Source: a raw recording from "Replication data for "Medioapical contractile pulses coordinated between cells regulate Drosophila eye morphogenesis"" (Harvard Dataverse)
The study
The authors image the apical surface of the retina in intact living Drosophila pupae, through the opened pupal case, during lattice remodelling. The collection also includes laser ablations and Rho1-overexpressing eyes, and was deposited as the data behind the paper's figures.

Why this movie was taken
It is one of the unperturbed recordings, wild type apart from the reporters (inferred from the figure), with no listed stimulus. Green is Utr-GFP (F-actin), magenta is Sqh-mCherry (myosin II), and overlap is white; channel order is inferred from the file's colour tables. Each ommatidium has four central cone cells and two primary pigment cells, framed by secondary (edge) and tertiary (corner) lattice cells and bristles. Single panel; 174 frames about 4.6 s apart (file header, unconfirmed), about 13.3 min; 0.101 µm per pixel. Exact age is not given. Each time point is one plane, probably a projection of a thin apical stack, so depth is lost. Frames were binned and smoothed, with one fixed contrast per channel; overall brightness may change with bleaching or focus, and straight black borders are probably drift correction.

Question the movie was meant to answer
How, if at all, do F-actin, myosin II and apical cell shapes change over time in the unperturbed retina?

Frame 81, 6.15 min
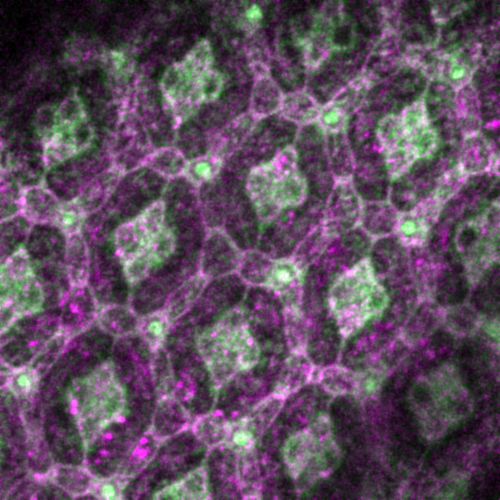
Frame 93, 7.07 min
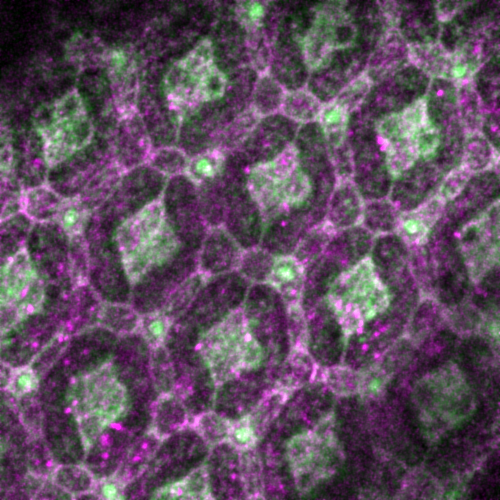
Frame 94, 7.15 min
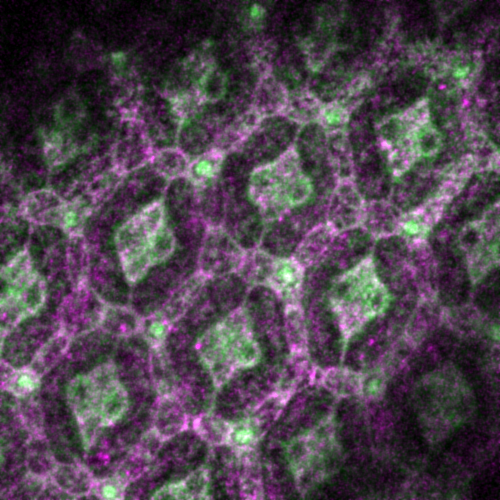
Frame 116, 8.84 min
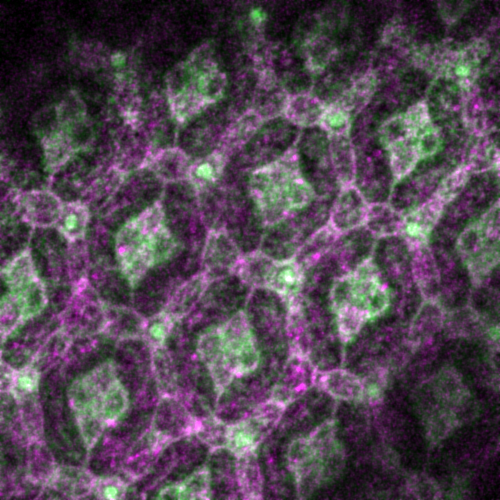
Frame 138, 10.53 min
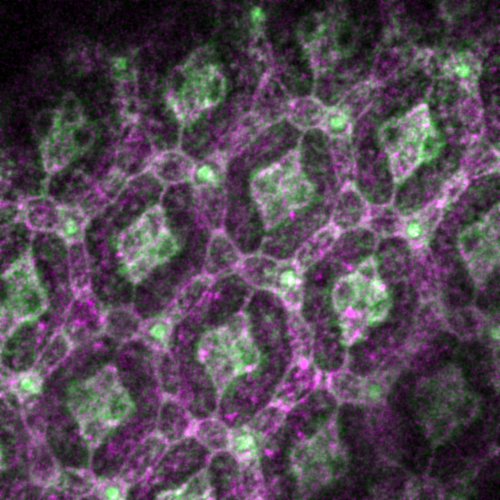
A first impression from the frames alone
A ring of myosin foci forms in a primary cell, and a patch later builds at nearly the same place. Seen: by about 5.4 to 5.7 min several foci form a small ring, roughly 1.5 µm across, with a darker centre; it loosens by 7.07 min. A diffuse round patch builds from about 11.2 min at nearly the same position in the cell and is still there at the end. Neither has a clear Utr-GFP counterpart. Inference: a fixed cortical site may assemble myosin repeatedly, perhaps around a membrane invagination, a vesicle or an adhesion to an underlying structure. The intervening focus jump means it could instead be one lasting structure that moved in and out of the imaged depth.

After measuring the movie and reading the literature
Myosin ring in eye cell vanishes with refocusing
In one support cell of one living fly eye, a ring of myosin about 1.4 micrometres wide forms and a round patch later brightens at the same spot, but the ring goes at the moment the microscope's focus jumps, so one recording cannot tell whether myosin gathered there twice or one object moved in and out of view.

Two limits come first. There is no z-stack or organelle marker, so depth and identity cannot be tested. And the test that focal drift made the ring appear came out against that idea.

What is seen is one ring and one later patch, in one primary pigment cell, in one of two movies. The ring is clearest in frames 71-81. It is about 1.4 um across, its centre is less than half as bright as its rim, and the F-actin reporter shows no matching ring. Its ring score is 52; the next low-actin site scores 24. Before frame 93 it fills in while its rim stays bright. From about frame 148 a filled patch brightens and lasts to the end. The centres lie 0.3-0.4 um apart, less than the ring's radius. The patch may have faint central F-actin signal: pixel correlation is 0.36.

The ring's end is focal. Between frames 93 and 94 the image jumps and the site suffers its largest fall of the movie; only 1 of 150 random low-actin sites falls as much. Of 60 red-only puncta elsewhere, 37 are lost at that step, against 3-10 of 42-64 at other steps just before it. The whole field dims only about 7%.

The beginnings are not settled. Raw correlations with focus measures are high (0.75-0.92), but before the jump they vanish or weaken once trends are removed (-0.17, 0.00, 0.36); after it they hold moderately (0.63, 0.43, 0.53). At one range of the focus proxy the site was brighter before the jump than after, 57-60 against 39-41; at the highest range they agree. The fall in puncta shrinks when brightness is normalised, and nearly disappears at the lowest threshold. A weaker disc between episodes favours one lasting body, but a lattice border lies close.

I infer one lasting round body, at about 50%, with two true assemblies at about 22%. The deposited planes are probably thin projections: depth is lost, so a shell sectioned at different levels, or objects at two depths, could give these pictures. Smoothing and averaging did not make the ring, which is visible in single deposited frames.

The nearest opened work shows Sqh-mCherry on salivary secretory vesicles, with F-actin arriving first. Red tags can also linger in lysosomes. A possibly new, actin-poor myosin ring remains, but the source paper could not be read and the second eye is a weak negative.

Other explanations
1. Two true assemblies at one site, the first reader's idea (about 22%). For: same site within 0.4 um; ring onset not explained by detrended focus measures; unequal signal at matched proxy 0.60-0.70; patch rises faster than the proxies. Against: the end of the first episode is the focal jump; residual disc between episodes.
2. One lasting body whose myosin really changes, with focus cutting the record (about 12%). For: ring fills in while rim brightness holds. Against: sectioning a shell at changing depth would look the same.
3. Two unrelated bodies near the same place (about 10%). For: different forms. Against: same site and size class.
4. Ordinary medioapical actomyosin pulse (about 4%). For: pulsing in primary cells is described (passage in PMC12848579). Against: no Utr ring; ring geometry.
5. Noise (about 2%). Against: score 52 against 24.
Identity is a separate question: a myosin coat, or mCherry retained in an endosome or lysosome (red tags can be cleaved and accumulate). Roughly even odds; untested. Hollow ring with shifting foci favours a coat; red-only signal favours retained mCherry.

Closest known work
Nearest opened: PMC10501449 (passages): Sqh-mCherry recruited to large secretory vesicles in the fly salivary gland after fusion. Same: same reporter, myosin on a round body. Differs: secretory gland, F-actin precedes and is needed for myosin. Left as possibly new: a Utr-poor Sqh ring of 1.4 um in one pupal primary pigment cell; its membrane and myosin nature are not shown.
PMC4686765 (passages): on salivary granules actin precedes Zip-GFP by 25 s. Same differences.
PMC12848579 (passages): Sqh on apical F-actin ribs in primary cells at 40 h; cites pulsing in primary cells. Same cell type, later age, no such ring in passages read.
PMC5443664 (passages): myosin at contacts and as a weak apical mesh in pupal ommatidia. Same tissue, no such ring in passages read.
PMC10085801 (passages): red tags cleaved and accumulating in worm lysosomes; supports the reporter by-product rival.
PMC4359923 (abstract only): actomyosin coats on fused lamellar bodies.

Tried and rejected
My earlier reading that focal drift explains both onsets: weakened, because pre-jump detrended correlations are -0.17, 0.00 and 0.36. Absolute-threshold puncta count (58 to 18): exaggerated by dimming; normalised counts 41 to 28 and 25 to 15, and at the lowest threshold only 66 to 61. Unmasked ring screen: mostly lattice cells, bristles and cone-cell edges, replaced by a low-Utr mask. Whole-crop template matching gave coarse shifts; upsampled phase correlation used. Spliced or repeated frames: none beyond the step. Global brightness as cause of the ring's loss: about 7%, too small. Separate Utr structure at the ring: not found.

